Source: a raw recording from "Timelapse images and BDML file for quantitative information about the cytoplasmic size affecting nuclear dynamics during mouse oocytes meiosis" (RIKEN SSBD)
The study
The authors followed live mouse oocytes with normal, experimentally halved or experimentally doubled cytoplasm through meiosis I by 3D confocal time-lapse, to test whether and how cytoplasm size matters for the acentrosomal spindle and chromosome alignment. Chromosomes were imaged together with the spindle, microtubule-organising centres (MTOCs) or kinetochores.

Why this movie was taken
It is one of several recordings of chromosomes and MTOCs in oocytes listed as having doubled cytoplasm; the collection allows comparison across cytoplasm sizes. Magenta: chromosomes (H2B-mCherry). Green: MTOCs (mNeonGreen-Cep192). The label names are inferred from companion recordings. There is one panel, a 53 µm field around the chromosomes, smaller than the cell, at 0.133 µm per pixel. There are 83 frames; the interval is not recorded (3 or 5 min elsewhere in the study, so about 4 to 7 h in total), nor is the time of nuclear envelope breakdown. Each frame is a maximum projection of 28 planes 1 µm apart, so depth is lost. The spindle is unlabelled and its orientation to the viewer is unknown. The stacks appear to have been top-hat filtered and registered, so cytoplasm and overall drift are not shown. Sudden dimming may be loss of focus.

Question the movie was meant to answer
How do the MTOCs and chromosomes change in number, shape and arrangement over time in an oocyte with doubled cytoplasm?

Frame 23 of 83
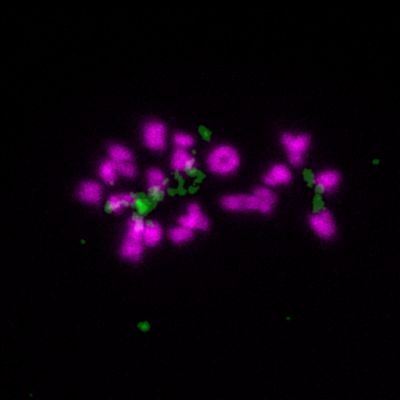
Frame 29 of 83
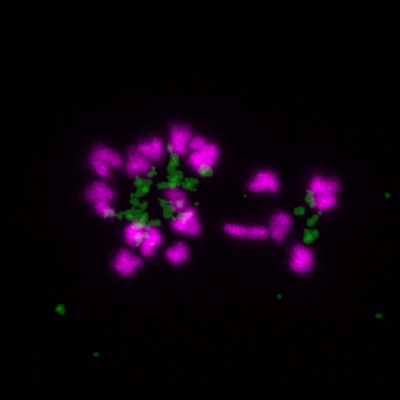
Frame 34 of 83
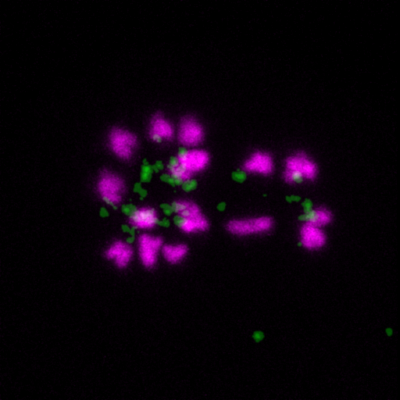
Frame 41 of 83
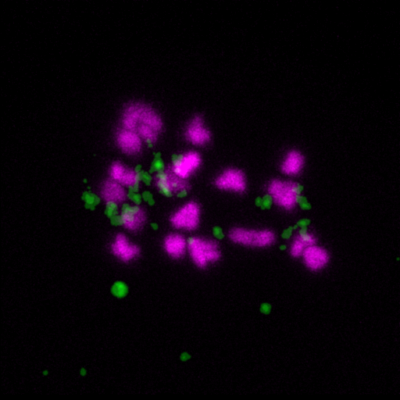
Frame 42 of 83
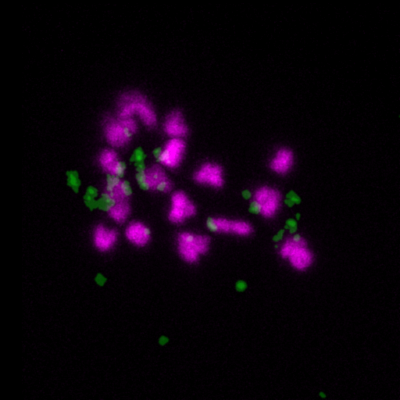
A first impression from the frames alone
Pole spacing may be set by the two MTOC domains before a bipolar spindle exists. Seen: two separate Cep192 domains lie about 23 µm apart by frame 23. They stay at a similar spacing while bivalents are still scattered, and become poles 24-28 µm apart at frames 49-74. The larger domain ends as the larger pole. Established: mouse oocyte spindles are usually described as forming from a microtubule ball whose MTOCs are then sorted apart along a lengthening axis. Inference: this cell may have joined two preformed asters by trafficking MTOCs and chromosomes between them, so length and pole inequality were inherited from an early layout. The notes treat the domains as pole seeds but not as a length template. Doubled cytoplasm may favour wide dispersal, but one cell cannot show it.

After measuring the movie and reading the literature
Early pole seeds are real; length template unproven
In this one enlarged mouse egg cell, two unequal clusters of spindle-organising material appear far apart while chromosomes are still scattered and can be followed into the two unequal spindle poles, but their spacing shrinks and grows on the way, so it is not shown to fix the spindle's length.

The tests that would settle the reader's idea (3D distances, labelled microtubules, many cells with windows set beforehand) cannot be run on these files. The test that could be run within cells came out against it: pole spacing is held in 0 of 5 movies.

What is seen is narrower. In this doubled oocyte two Cep192 domains separate by frame 14, while bivalents are scattered, with little signal between them. Followed frame by frame, their axis never jumps, and the smaller domain stays smaller in 67 of 67 frames up to frame 80. They are therefore the later poles. This is one cell; in the other four movies the initially smaller group does not always stay smaller (24/40, 18/27, 20/31, 9/10 frames).

Spacing is similar early and late but not constant: 21.2 µm at frames 19-28, 17.6 at 34-38, 23.7 at 49-56, 24.9 at 69-74. Relative to the chromosomes the larger domain moves outward and the smaller one inward, and Cep192 fragments collect on the outer side of the larger cluster in frames 39-50. The smaller domain's share rises from 0.16 to 0.37, though a strict filter that loses pole pieces lowers the late value to 0.29. Early layout is partly kept and partly re-sorted.

Some evidence favours a template. Across five movies early and late spacing rank together: r=0.88, permutation p=0.017, and 0.95 with another early window. But windows were chosen after looking, doubled cells alone give p=0.083, and a later window gives r=0.55. MTOC amount, microtubule capacity or a fixed tilt could produce the ranking. Maximum projection could also create the dip: one sister spindle falls from about 31 to under 12 µm and recovers. It could not create two domains.

The pole-seed part is in print. PMC6063951 describes two major MTOC clusters soon after envelope breakdown that become the poles and are unequal throughout meiosis I. Asymmetric spindles that later equalise are reported in PMC4501430; this cell begins with one dominant ribbon, so poor fragmentation is a plausible but untested cause. Spindle elongation from a sphere depends on KIF11 (PMC12457643), and forced long early spindles shorten to control-like length (PMC5797964).

Whether two asters joined cannot be told without microtubules. The inferred source paper was not available. Left as possibly new is the spacing-length link, at about 10%.

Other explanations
(1) Length template: early spacing sets metaphase length. For: five movies, r=0.88, permutation p=0.017; alternative early windows r=0.87 (p=0.05, leave-one-out 0.76-0.97) and r=0.95 (p=0.01, leave-one-out 0.93-0.99). Against: windows chosen after looking, n=5; doubled cells alone r=0.91, p=0.083; later pre-metaphase window r=0.55, p=0.33, leave-one-out 0.15-0.81; spacing changes within all 5 cells; early-to-late ratios range 1.03-1.53. MTOC amount, microtubule capacity or a fixed tilt per cell would give the same ranking. About 10%. (2) Projection or tilt. Could make a constant 3D distance dip, or hide a changing one. L7 falls from about 31 to 7-11 µm at frames 59-65 and returns; main falls to about 16.6 at 80-83. The 34-38 dip comes with MTOC rearrangement but tilt is not excluded. About 40% as a partial cause of the dip; it cannot create two domains. (3) Spacing follows chromosome scatter. For: r=0.51, 0.72, 0.79 in L7, L12, 3A. Against: r=0.04 in main. About 20% as a contributor. (4) Two separate asters joined. For: L12 frames 22-38 show two MTOC clusters each ringed by chromosomes; main 23-33 similar. One elongated array is equally possible without microtubules. About 35%, cannot tell. (5) Clustering artefact: two clusters are always returned, but the gap, images and 67-frame continuity exclude it in main, under 5%; in 3A and control the two-group fit is poor early (axis range 104° and 88°).

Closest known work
Nearest: PMC6063951 (opened, passages). Same: live Cep192, two major MTOC clusters soon after NEBD become the poles, unequal at 1-2 h and throughout MI (n=9 and 11 oocytes). Differs: not cytoplasm-doubled, and no spacing-versus-length test in the passages read; that test is all that is left as possibly new, and it is unproven here. PMC4501430 (opened, passages): MTOC fragmentation then regrouping; asymmetric spindles transiently in controls and longer after PLK1 inhibition, equalising later; no length template. PMC12457643 (opened, passages): control spindle starts spherical and KIF11 elongates it; Cep192 pole distance appeared smaller with less KIF11. PMC5797964 (opened, passages): inside-out assembly; HSET excess gives early long spindles that shorten to control-like length. PMC7253481 (opened, passages): multiple attempts from an apolar or multipolar mass. PMC8024892, PMC3010075 and PMC5716262: not available, citation only. PMC4728387 and PMC4757572: seen in search only.

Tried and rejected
First script failed on a missing module. Threshold and distance filters varied: the tight filter drops part of the right pole and gave bad clusterings at 66 and 68, so 9 µm was used; 12 µm agrees. Tracing the small domain to one frame-1 patch: rejected, signal too faint at frames 10-13. Early-late correlation as proof of a template: rejected, post hoc windows, n=5, window dependence. Inherited inequality as a general rule: rejected, 1 of 5 movies. Depth and microtubule layout cannot be recovered. L12 frames 44-68 are missing.

